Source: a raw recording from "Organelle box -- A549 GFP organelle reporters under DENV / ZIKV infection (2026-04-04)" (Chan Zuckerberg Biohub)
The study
Live A549 human lung adenocarcinoma cells, each well carrying one GFP-tagged organelle marker, were imaged in 3D every 6 h on a spinning-disk confocal under three conditions: uninfected, Dengue virus and Zika virus. The collection covers seven markers; for this one there are nine fields per condition, from one well each.

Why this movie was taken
It is one field of the Zika virus well (D6), one of many recorded as a survey and not chosen for what it shows. Left panel: GFP-tagged PEX3, a peroxisome marker, as a maximum projection that may not span the whole cell depth (gamma 0.7, fixed contrast; brightest parts can saturate). Right panel: label-free phase of the same field, one plane. Scale 0.352 µm per pixel. Five frames, at 0, 6, 12, 18 and 24 h after the first; filming began a few hours after virus was added, exact delay and dose not given. No channel reports which cells are infected. Cells can move, divide or detach unseen between frames. Bleaching, drift and focus are uncorrected. Uninfected (D4) and Dengue (D5) movies share the layout; fields of one well may overlap and are not independent replicates.

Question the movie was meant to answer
Do the distribution, number or brightness of the PEX3-marked peroxisomes, or the cells' shape and density, change over 24 h in the Zika virus well, and does any change differ from that in the uninfected control?

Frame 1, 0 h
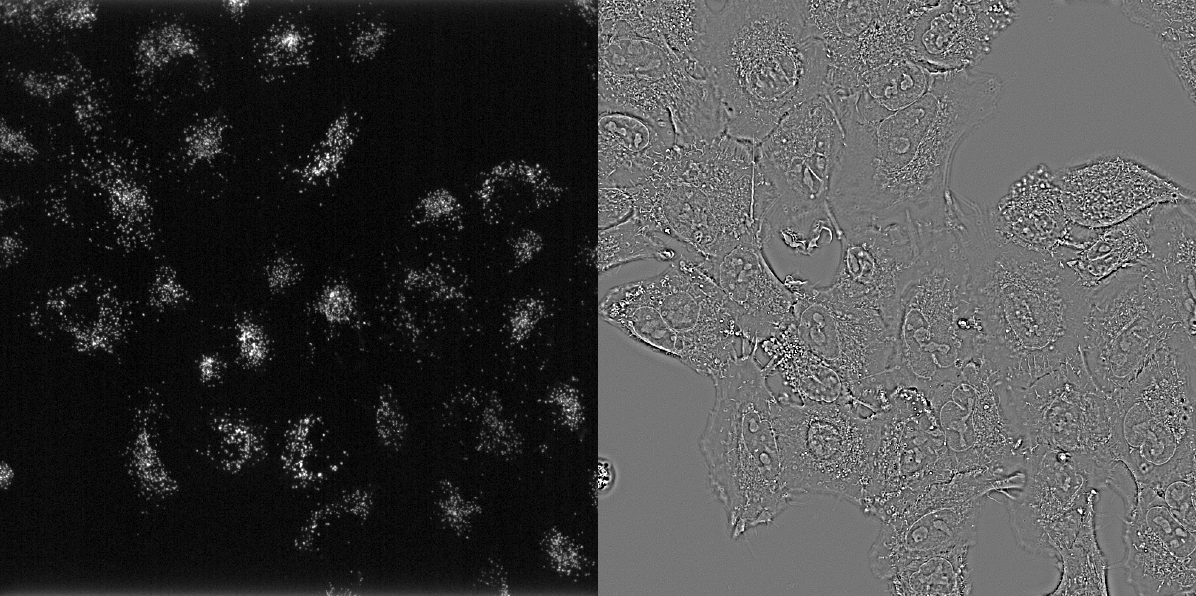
These A549 cells, flat epithelial cells from a lung tumour, carry GFP-tagged PEX3, a peroxisomal membrane protein. PEX3 docks the chaperone PEX19, which delivers newly made membrane proteins, so it is needed to build the organelle. Peroxisomes break down very-long-chain fatty acids, make ether-lipid precursors and handle hydrogen peroxide. They also carry some MAVS, an antiviral signalling adaptor. Zika virus replicates on remodelled ER membranes near the nucleus. In other work its capsid protein binds PEX19 and lowers peroxisome number, though the loss does not require that binding [PMC8874546]. The experiment asks whether loss, clustering or cell damage follows here.

At this point the cells form a living, incomplete sheet: most are well spread, with intact nuclei and nucleoli, beside open, cell-free ground. A few are thicker and more granular, and one lies rounded on the open ground just off the sheet, either dividing or dying. Peroxisomes are separate puncta. Many cells already hold most of them in a patch on one side of the nucleus, where microtubules probably converge, while others form rings or arcs around it; one-sided packing is therefore part of the starting state. Their density and brightness differ between cells, probably through reporter expression, cell thickness and shape. Virus was added hours ago, so this is not a pre-infection baseline, and nothing identifies infected cells; nothing here yet points to a viral effect.

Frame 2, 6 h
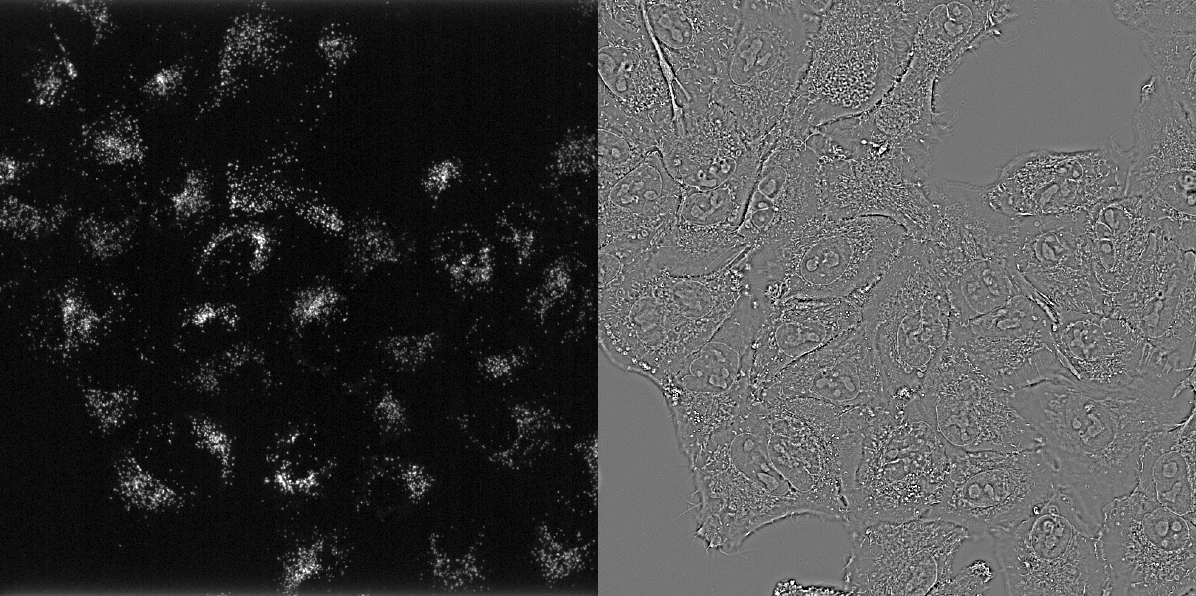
The A549 cells are still actively migrating and rearranging. Over six hours they have closed most of the small gap inside the sheet, where a well-spread cell with an intact nucleus now lies, while the larger open areas remain. The thick, granular group beside the upper clearing has given way to flatter cells with visible nuclei, so their earlier compact shape was probably a temporary state or they moved away. The rounded marginal cell is gone from view, its fate unknown.

Peroxisomes remain abundant, separate puncta. Several cells hold them to one side of the nucleus or as a crescent around it, as in the cell by the closed gap. Peroxisomes travel on microtubules, so this asymmetry probably follows the cells' repolarising and spreading; early ER remodelling by virus could also displace them, but similar arcs existed at 0 h. With cells hard to match across six hours, the frames show neither clear peroxisome loss nor widespread cell damage.

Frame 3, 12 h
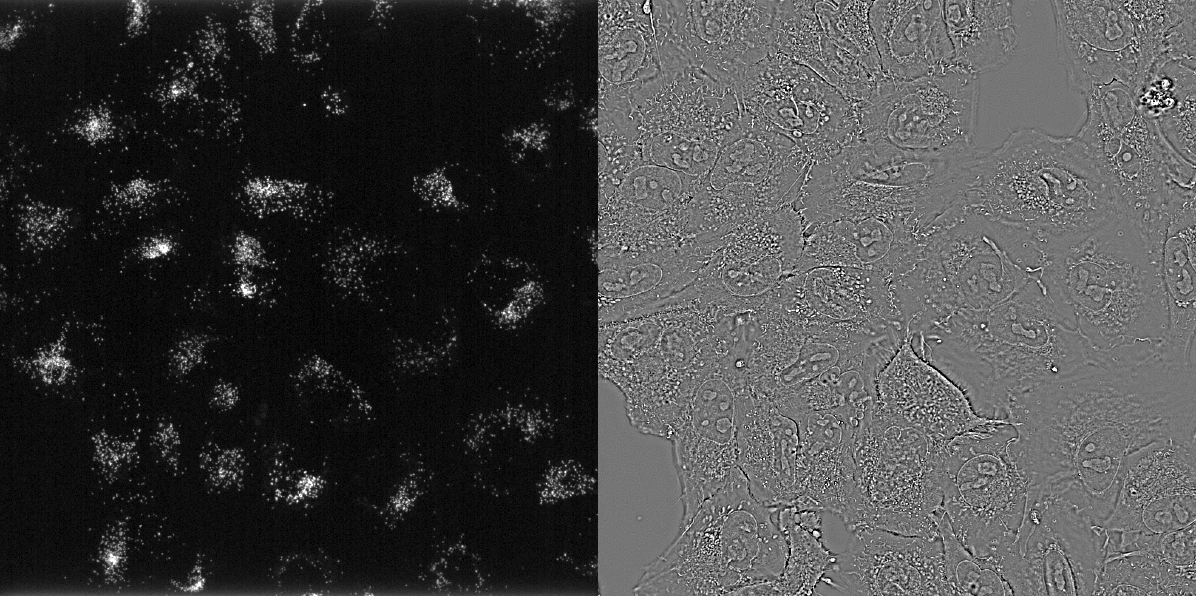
The A549 sheet keeps spreading into free space: the upper clearing has narrowed as broad, flat cells advance from its sides, and cells now occupy much of the small bay at the lower edge. Most keep intact nuclei and nucleoli, so the population is still motile and largely healthy. Two exceptions appear: a cluster of refractile, vesicle-like bodies at the right margin, probably a dying cell or its remains, and a thick, granular cell in the sheet's centre with sharp, drawn-in edges. The latter may be contracting from stress, infection or ordinary rearrangement, and sparse, separate peroxisomes still lie over it.

Peroxisomes remain plentiful elsewhere. In a few cells they pack into a dense patch, probably beside the nucleus where microtubules converge, while neighbours keep them scattered or in arcs. Comparable patches existed at 6 h, so this is not clear virus-driven clustering. Isolated death or contraction also occurs in uninfected cultures; only the matched control can tell whether it is excessive here.

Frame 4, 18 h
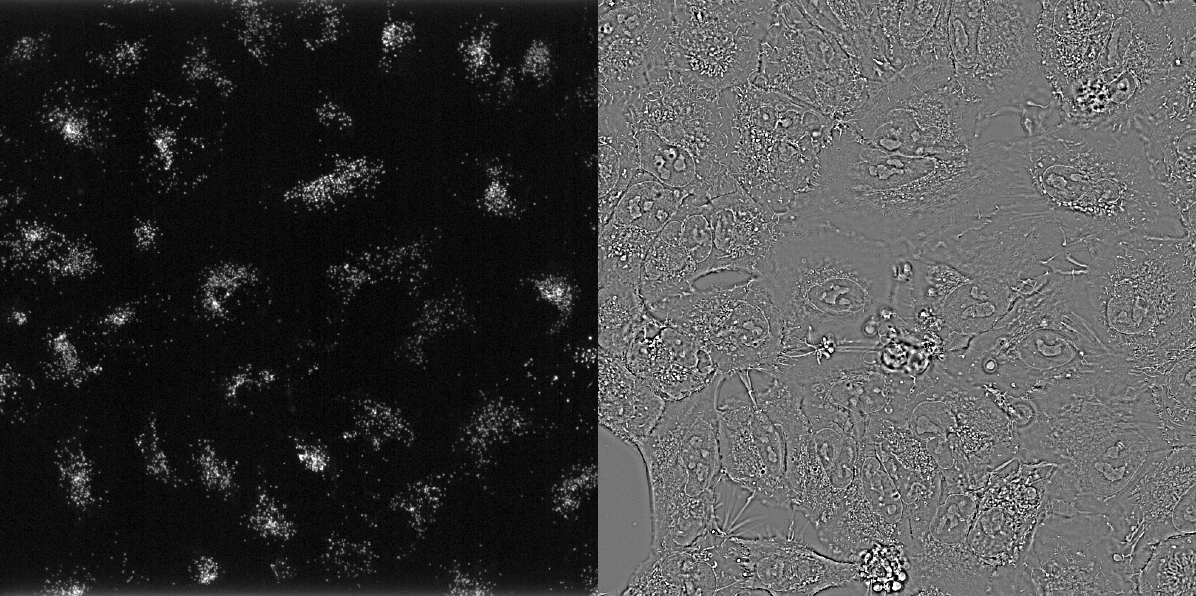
Cell death is now more evident, while the surviving A549 cells keep spreading. Refractile, blebbed bodies occupy three places: the sheet's centre, its lower edge and the upper right, where the last may be the 12 h remnant displaced. The central one lies near where the contracted, granular cell stood, so that cell may have detached and died, though the link is unproven. It has almost no PEX3 puncta, as expected if its membranes have broken down, but it may also sit above the imaged depth. Two further cells look strained yet keep separate puncta: a granular, sharp-edged one in the lower sheet and a rounded one near the left clearing, drawn away from its neighbours with small clear pockets at its rim. Three uninfected fields show far less refractile material at this time, which makes ordinary turnover alone less likely. Zika has been reported to kill A549 cells, mostly later than this [PMC7349056], and nothing shows that these cells are infected.

Around them, broad cells with intact nuclei nearly close the upper clearing and advance into the left one. Thin fibres across a small lower gap suggest neighbours pulling apart while still attached. Living cells retain many separate peroxisomes, including a crescent around one flat cell's nucleus and an elongated band in a stretched cell. Their arrangement still follows cell shape, without clear general loss or clustering.

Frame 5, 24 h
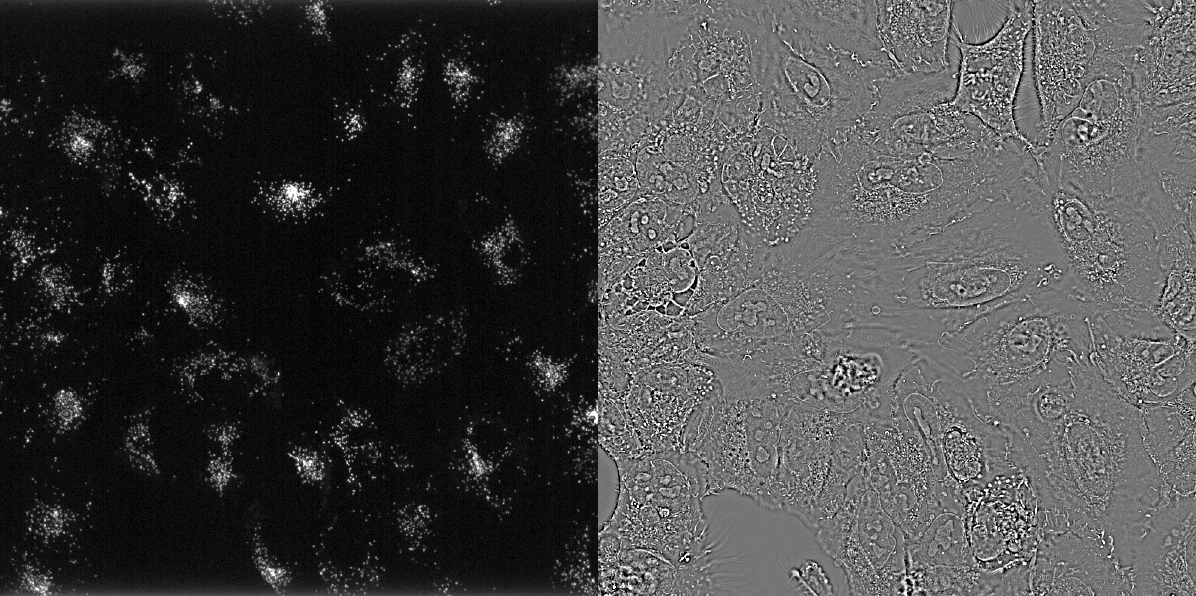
The A549 sheet is now both closing and coming apart. The left clearing has nearly closed, but the lower gap has opened into a broad clearing edged with retraction fibres. The stretched cell that bordered it at 18 h is no longer spread there, and a shrunken body almost without puncta lies in the opening, so that cell's retraction or death probably let the gap widen. The blebbed body beside it is not clearly gone: a refractile remnant remains at the edge of view, about 11 µm away. Near the upper margin a cell has drawn in to a thick, angular shape, probably pulling open the slits beside it. A granular, sharp-edged cell persists lower down. At the left a rounded cell sits in a honeycomb of clear pockets crossed by thin strands, with its nucleus and puncta still present. It may be shrinking from its neighbours or filling with vacuoles. Similar pocketed cells occur in two other Zika fields and in none of three uninfected fields at this time.

The central dead remnant now gives a faint haze rather than puncta of its own, either released reporter or autofluorescence. In what is probably the same spread cell, the elongated peroxisome band has gathered into a dense cluster at the nucleus, perhaps by dynein-driven transport; virus-induced ER remodelling is another possibility. Others keep scattered peroxisomes or wide arcs. Over 24 h, peroxisomes per cell show no clear loss. Cell damage exceeds that in the uninfected fields, though infection of any one cell is unproven.

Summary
PEX3 helps insert membrane proteins into peroxisomes, which microtubule motors then position. In these A549 cells, the tagged organelles stay separate and abundant for 24 h, while the sheet around them rearranges and some cells die. At 0 h the sheet is incomplete, and peroxisomes already lie in one-sided patches, rings or arcs around nuclei. By 6 h migrating cells have closed most of a small internal gap, and by 12 h they are narrowing the upper clearing. One central cell has contracted and a probable dying cell lies at the right margin. At 18 h blebbed bodies occupy three places, and the central one has almost no puncta, fitting membrane breakdown or a position above the imaged depth. At 24 h the left clearing has nearly closed, but slits flank a contracted cell near the upper margin and a broad lower clearing has opened where a stretched cell stood. A rounded cell at the left sits among clear pockets. Cell-free ground falls from about 21% to 3%, and most cells keep intact nuclei.

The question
Peroxisomes: no general change is evident. Detected puncta per perinuclear patch, a rough stand-in for a cell, were about 66, 73 and 67 at 0, 12 and 24 h. At 24 h three Zika fields gave 55 to 67 and three uninfected fields 53 to 71. The share of dense patches overlapped too. Modest or late loss is not excluded: infected cells are unmarked, and in other human cells Zika lowered peroxisome proteins by 24 h and more strongly by 48 h [PMC6678468].

Cells: here the conditions differ. Refractile and granular material was similarly scarce in both at 0 h, but by 24 h covered four to eight times more area in the Zika fields than in the uninfected ones. PEX3 patches rose little in the Zika fields (37 to 36 here, 22 to 23 and 35 to 42 elsewhere) but clearly in the uninfected ones (32 to 43, 20 to 37, 18 to 50), suggesting less net gain of cells, although starting densities differed and cells can migrate. This fits a virus effect, but each condition is one well, and there is no pre-infection frame.

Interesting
1. A pocketed, rounded cell with puncta appears at 24 h, with similar cells in two other Zika fields and none in three uninfected ones. It may be shrinking while tethered to neighbours, forming vacuoles, as Zika does in neural progenitors [PMC9555206], or being engulfed. Confidence in the difference is moderate, in its cause low. Membrane and ER dyes with viral envelope staining would separate them.

2. Peroxisomes in one broad cell, probably the same from 12 to 24 h, go from a patch with a tail to a long band and then a tight juxtanuclear cluster, denser than any in the uninfected fields at 24 h, though a Zika field held an equally dense one at 0 h. Motor transport could explain this, as could ER gathered at the microtubule-organising centre, where Zika replication vesicles cluster in A549 cells [PMC13288479]. Confidence in the cause is low; minute-scale imaging with dynein inhibition, then double-stranded RNA and tubulin staining, would test it.

3. The lower gap opens after fibres stretch across it at 18 h, as the cell bordering it is lost from the spread sheet. Death or detachment of that cell, local contractility or weakened adhesion could cause this; the opening is clear, the cause uncertain. A caspase reporter with myosin inhibition, in matched wells, would test it.

